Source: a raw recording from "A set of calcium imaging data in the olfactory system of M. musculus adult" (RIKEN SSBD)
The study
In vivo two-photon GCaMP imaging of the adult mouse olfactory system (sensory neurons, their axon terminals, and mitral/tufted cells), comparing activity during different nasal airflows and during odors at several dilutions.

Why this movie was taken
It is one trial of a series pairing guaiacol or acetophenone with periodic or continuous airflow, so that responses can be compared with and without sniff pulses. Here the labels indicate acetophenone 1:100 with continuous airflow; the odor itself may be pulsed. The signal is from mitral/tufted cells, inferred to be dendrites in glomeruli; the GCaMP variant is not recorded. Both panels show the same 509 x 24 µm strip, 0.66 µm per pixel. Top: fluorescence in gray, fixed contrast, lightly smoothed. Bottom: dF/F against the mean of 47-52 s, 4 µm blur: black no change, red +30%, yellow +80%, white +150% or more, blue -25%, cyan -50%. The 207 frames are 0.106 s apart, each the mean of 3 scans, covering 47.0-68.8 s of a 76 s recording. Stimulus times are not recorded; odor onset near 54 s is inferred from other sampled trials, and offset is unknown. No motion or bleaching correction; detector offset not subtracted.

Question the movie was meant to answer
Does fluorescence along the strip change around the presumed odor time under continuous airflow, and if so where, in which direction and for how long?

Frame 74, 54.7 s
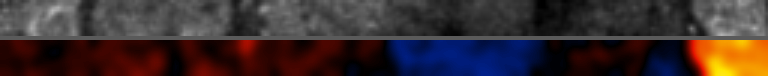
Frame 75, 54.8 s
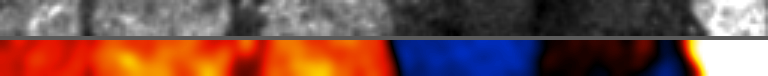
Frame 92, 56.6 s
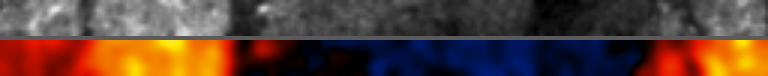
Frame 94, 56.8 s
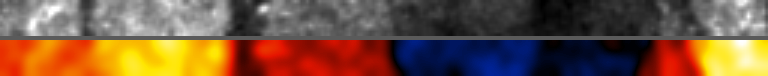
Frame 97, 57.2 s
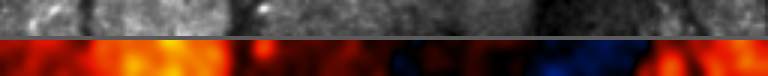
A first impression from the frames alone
The suppression rhythm may start one or two cycles before any strong excitation. The notes say the 0.6 s rhythm was absent before odor, yet they record dips of about 5% in this glomerulus near 53.6 and 54.2 s. Extrapolating the later dips (54.9, 55.6, 56.2 s) backwards by about 0.6-0.65 s lands close to both. The 54.4 s sheet frame still shows part of the glomerulus slightly low. At 54.7 s its whole width is already about 10% low, while the left half is only 4-10% up. Inhibition relayed from strongly active neighboring tufts should follow their excitation, so early dips would point to a pressure or airflow change at the valve reaching a mechanosensitive channel, or to a very sensitive inhibitory odor channel. This is inference: the early dips are small and only two in number.

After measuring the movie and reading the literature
Early dimming before odor response is probably chance
Two faint dimmings in one mouse smell-center glomerulus just before an odor response are no better timed to the later rhythm than ordinary background flicker, and none of three steady-airflow recordings shows an early rhythm, although a very weak one could have been missed.

What cannot be done comes first: there is no valve record, pressure trace, empty pulse or source paper to read, only three continuous-airflow trials were available, and the test in any one of them is only moderately sensitive. The verdict is therefore 'probably chance', not proof of absence.

A glomerulus right of center dims and recovers every 0.605 s while acetophenone is on under continuous airflow. The first reader suspected that this suppression starts one or two cycles before strong excitation. The two small dips are real pixel values: -5.3% at 53.56 s and -4.7% at 54.19 s. They are not shown to belong to the rhythm. The glomerulus fluctuates with an SD of 2.7%, dipped by 4.5% at 52.82 s, and the later rhythm projects back to times that miss the two dips by about a quarter cycle. In-phase modulation before onset has the wrong sign (p = 0.69). With the period left free the match improves, but 31% of arbitrary times do as well.

None of the three continuous trials (0 of 3) passes either timing test, in the color or the gray panel. Both periodic-airflow trials (2 of 2) show a pre-odor rhythm by the same measures, though a much larger one. For two 5% dips like those claimed, power is 0.50 to 0.63 per trial; all three trials together would miss them about 7% of the time if they were always present. Dips of 2 to 3% could escape.

The second argument compared the target only with the left half of the strip. At 54.72 s the target is 10% low while the left is barely up, as stated, but the right-edge glomerulus is already up 62%. In 2 of 2 continuous acetophenone trials both cross 3 SD in the same frame; in the one guaiacol trial a smaller dip follows.

One measurement goes the other way. Averaged over the two acetophenone trials, the target is 4.8% low one frame earlier, which 0.07% of baseline frame pairings match. It was found after looking at about seven frames, and each trial alone is weak. A lead of up to 0.1 s is possible.

Motion and codec bleeding do not explain the dips; three-scan averaging cannot create a 0.6 s rhythm but blurs onset order. The cause of the true suppression is untested. The nearest opened paper, PMC12236928, finds early glomeruli suppressing later ones within about 30 ms, so ordinary relay fits within a frame, as do a flow step and reduced sensory firing.

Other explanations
1. Valve or pressure cue one or two cycles early: about 5%. For: G4 has the largest airflow modulation among the measured glomeruli in trial 76 (0.187, R2 0.98); with a free period the dips come closer. Against: 0 of 3 trials pass; power is moderate only.
2. Very sensitive inhibitory channel with early cycles: about 3%. Same evidence against; the second acetophenone trial does not repeat it.
Causes of the TRUE first dip at odor arrival (none tested; rough, inferred shares):
3. Lateral inhibition from early-activated glomeruli, about 45%. For: same-frame G7 onset in 2 of 2 acetophenone trials; differenced traces anticorrelate with G2 (-0.83, -0.68) and G7 (-0.55, -0.37). Against: positive correlation with G3 (0.43, 0.65) and G6 (0.84, 0.79), and the 54.62 s lead. Any unseen glomerulus could be earlier.
4. Flow or pressure step, about 30%. For: airflow sensitivity, a dip with both odors. Against: -15 to -17% for acetophenone versus -8% for guaiacol, which follows G7.
5. Lowered tonic sensory-neuron firing, about 25%; needs sensory-axon imaging.
Artefacts: 6. Motion, under 2%: pre-onset shifts have SD 0.03-0.07 display pixels (about 0.02 original pixels), zero at 53.56, 54.19 and 54.62 s in trial 73; correlation of G4 with shift is weak but not nil (-0.31 to +0.16). 7. Averaging or excerpting: three-scan means at 0.106 s sample a 0.6 s cycle about six times and cannot invent it; they do blur onset order. Backward bleeding by the video codec is not seen: G7 is at +0.0% (trial 73) and -7% (trial 77) in the frame before its jump. Detector offset is not subtracted, so dF/F sizes are understated but timing is not.

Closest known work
Nearest opened: PMC12236928 (passages): early-activated glomeruli suppress output cells of later ones, from about 30 ms and for over 180 ms. Same: fast suppression at odor onset, within one of our frames. Differs: optogenetic probing of cells assigned to identified glomeruli. Nothing firm is left as new; only a possible sub-frame lead.
PMC7378796 (opened at passages): sniff-locked GCaMP signals, calcium lagging spikes by 75-100 ms, about one frame here. Differs: no continuous flow.
PMC11908152 (opened at passages): two-photon imaging of mitral/tufted glomeruli in awake mice; more excitation goes with more suppression in subsets. Differs: no airflow control or cycle phase.
PMC13116878 (opened at passages): reports that airflow drives about half of glomeruli in sensory axons and 80% in mitral cells (citing earlier work). Differs: basal activity maps.
PMC7335155 (not opened, abstract): sensory-neuron antagonism, a lead for rival 5.
No paper found in these searches reports a suppression rhythm preceding excitation.

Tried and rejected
Sinusoid fit with back-projection; sliding-window in-phase projection (two and three cycles); floating-period comb; both repeated on the gray panel (73: p = 0.69 and 0.30; 74: 1.00 and 0.85; 77: 0.61 and 0.64); power with one-sided dips; baseline spectra (2-25% of power at 1.45-1.85 Hz in continuous trials, so trial 77 has some); registration. Sliding windows overlap, so p values are ranks within one trial, not independent samples. Corr of 73 with 74 before onset: -0.26 at zero lag, -0.38 to +0.24 over lags to 3 frames.
Against my reading: low power for 2-5% dips; the comb in trial 73 is above its median; G4 low at 54.62 s in the pair mean; G6 also low then (pair mean z = -2.7, but baseline minimum -2.6; trial 73 alone -2.7 at 54.41 s, below its baseline minimum of -2.0). Trial 74's G2 rises +10 to +13% at 54.41-54.51 s, an early excitation not pursued. One call-14 loop failed after its main output and was rerun; a check's printout was cut in trial 79.

